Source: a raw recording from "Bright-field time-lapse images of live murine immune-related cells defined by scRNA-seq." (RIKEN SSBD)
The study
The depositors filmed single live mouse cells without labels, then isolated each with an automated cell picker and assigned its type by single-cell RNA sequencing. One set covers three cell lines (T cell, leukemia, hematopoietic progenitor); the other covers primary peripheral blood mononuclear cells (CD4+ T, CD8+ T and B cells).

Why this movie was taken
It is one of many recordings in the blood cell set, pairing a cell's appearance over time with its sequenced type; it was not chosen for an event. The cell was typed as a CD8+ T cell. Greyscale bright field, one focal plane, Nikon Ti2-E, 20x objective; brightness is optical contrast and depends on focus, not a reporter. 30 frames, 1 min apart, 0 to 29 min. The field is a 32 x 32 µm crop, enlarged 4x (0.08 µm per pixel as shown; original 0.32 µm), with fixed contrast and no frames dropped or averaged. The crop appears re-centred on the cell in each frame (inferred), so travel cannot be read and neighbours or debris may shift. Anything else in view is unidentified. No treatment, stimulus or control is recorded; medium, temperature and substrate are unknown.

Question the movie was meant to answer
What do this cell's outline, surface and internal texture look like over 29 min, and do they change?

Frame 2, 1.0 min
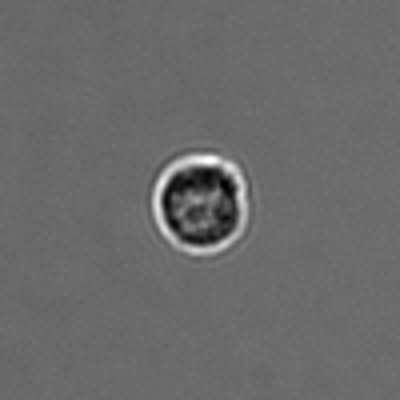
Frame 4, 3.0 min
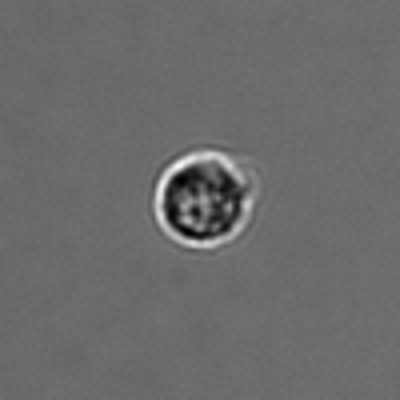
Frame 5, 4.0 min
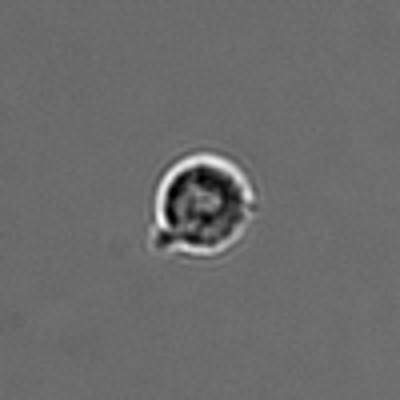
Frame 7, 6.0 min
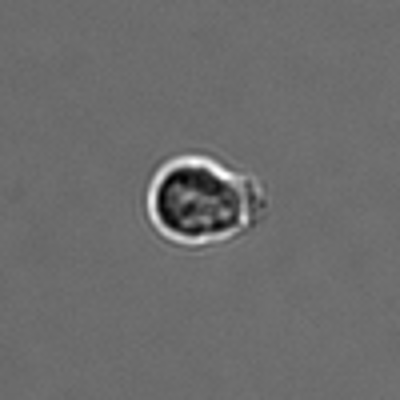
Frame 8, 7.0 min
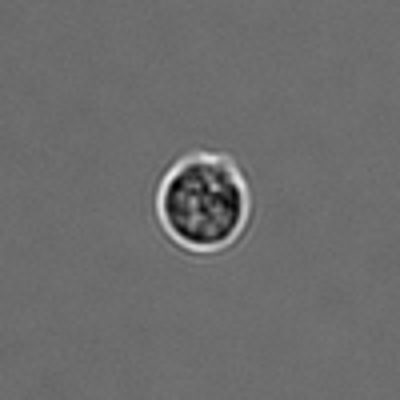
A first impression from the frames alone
Background marks may reveal hidden relative travel toward the side that protrudes. The notes call travel unreadable because the crop follows the cell. However, faint marks seem to shift steadily past it: roughly 5 µm per minute over 1 to 5 min, about 6 µm from 15 to 16 min, and about 10 to 13 µm per minute over 20 to 22 and 24 to 25 min (estimates by eye from very weak contrast). All shift in broadly the same direction, away from the side where the 6 and 9 min lobes, the 15 min knob and the 21 min corner stand. If the marks are fixed to the dish or optics, the cell travels toward its protruding side, which would make the ragged end the front. If they float, fluid is passing an anchored cell that protrudes upstream. Apparent travel that is no slower while the cell is round would favour passive drift or rolling over crawling in the late phase.

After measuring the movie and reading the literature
Cropped movie hides a long, straight cell journey
Faint fixed grain and specks behind this one blood T cell show that it moved about 240 µm in a nearly straight line in 29 minutes, faster after it rounded up, but whether it crawled or was carried could not be settled.

Whether this cell crawled or was carried is not settled: no drifting particle and no same-plate neighbour is available. That it travelled is clear. The record says travel cannot be read from the crop, yet a fixed grain in the background registers in 29 of 29 frame pairs. Shifts add up in 24 of 24 tests, known shifts are recovered in 60 of 60, and tracked spots agree in 8 of 8 steps to within 1.6 px. The cell moved about 241 µm in 29 min, straightness 0.98, rising from about 4 to 13 µm/min. The reader's estimates by eye were accurate.

Could processing have made this? The marks slide because the depositors' crop follows the cell; that is the source of the apparent shift and also what lets the path be recovered. No frames were averaged or projected, and enlargement alone cannot create shifts that close and match independent spots. The grain recurs in a movie from another plate (r 0.77), so it most likely belongs to camera or optics. Background brightness rises as the path predicts (7.35 against 7.28 levels, though stepwise r is only 0.55). One ringed dot is missing from the other movie and so is probably on the specimen. Stage drift is unlikely but rests partly on that one dot.

The reader's inference that the ragged end is the front is partly supported. For it: in frames 1-16 the broken halo faced forward in 16 of 16 frames, with an early coupling of motion to that side just short of significance (p 0.057). Against it: over the whole movie coupling was weak (p 0.14), although a 2.9 µm/min component would have been found 97% of the time; and in frames 17-30 the cell was round and moved faster, 10.7 against 6.6 µm/min, with the gap turned away from travel. The link between speed and roundness may only reflect a shared time trend, since it vanishes after detrending.

Of 6 movies, 3 show long straight travel, 1 wanders and 2 stay put. One traveller is an almost round B cell that was parked for 18 min. The three straight paths share one quadrant. I put passive transport as the main cause at about 55%, mixed at 20%, crawling at 20%. This is inference from one cell and two comparable ones.

The nearest opened paper aligns bright-field frames to remove stage drift. What is new is only that these crops keep enough camera grain to restore trajectories. Full-field recordings with beads or neighbours would decide the cause.

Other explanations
1. Mixed, weak early crawling over drift: about 20%. For: early coupling p 0.057 and 16/16 forward halo gaps; the early test has only 50% power at 1.9 µm/min and 80% at 2.9. 2. Mainly active adhesive crawling: about 20%. For: forward gap early, ordinary speed. Against: a component of 2.9 µm/min or more tied to the momentary ragged side should have been detected; in frames 17-30 the gap points to 129 degrees while travel stays near 45. Crawling on a stable heading not tied to the momentary gap is not excluded. 3. Stage drift or repositioning: about 5%. Against: tracked spots keep camera position, and mean crop-fixed background is at noise (SD 0.147, expected 0.143). Limits: only one dot was tested as specimen-borne, new dust on the camera could mimic it, and the stationary controls are from plate5. 4. Floating marks passing an anchored cell: under 2%; the camera-fixed grain gives the same displacement. 5. Noise: rejected. Rolling against sliding: cannot tell. Main-movie texture correlation against speed rho -0.20, p 0.30; plate6_90 -0.43, p 0.02, but the stationary plate5_38 gives the same -0.43, so the test is not specific. Halo-gap caution: late 129 degrees resembles plate5 cells (134, 136), which suggests optical bias, but plate3_94 (-5) and plate6_90 (-20) do not share it.

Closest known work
Nearest opened: PMC11355451, bright-field time-lapse frames aligned without fiducials to remove stage drift and jitter. Same: displacement read from background. Different, and what is left as new: here camera grain restores the path of a cell in a published cell-centred crop, for this dataset. PMC10651737 (opened): review of T cells migrating up or down flow on ICAM-1/VCAM-1; same question of front against flow, but flow and ligand are controlled there and unknown here. PMC12994749 (opened): model and 3D gel experiments do not support adhesion-free bleb swimming as a fast T-cell mode; makes free swimming unlikely here, in another setting. PMC5775504 (opened by keyword): T cells on stimulatory 2D surfaces; passages gave no usable speed. PMC11520405 (abstract only): immune cells above 10 µm/min in label-free movies. PMC4865483 (abstract only): above 10 µm/min in lymph node, non-directional.

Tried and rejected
Inscribed-circle protrusion angles gave no link to step angle (mean cos 0.05, p 0.32) but are unreliable in frames 10, 11 and 14, so they are not used as evidence; halo-gap direction was used instead. The first residual test (p 0.39) removed only the mean gap direction; a detrended version with injected power was run. Mosaic matching: 1 of 15 movie pairs matched, the other 14 were at null level, as expected if they lie elsewhere on the sensor. Texture correlation as a rolling test was not specific. plate5_60 keeps its texture at r 0.99 throughout, so it may be an inert cell: a good control for camera and stage, a poor one for live behaviour. A search for floating tracers found none.

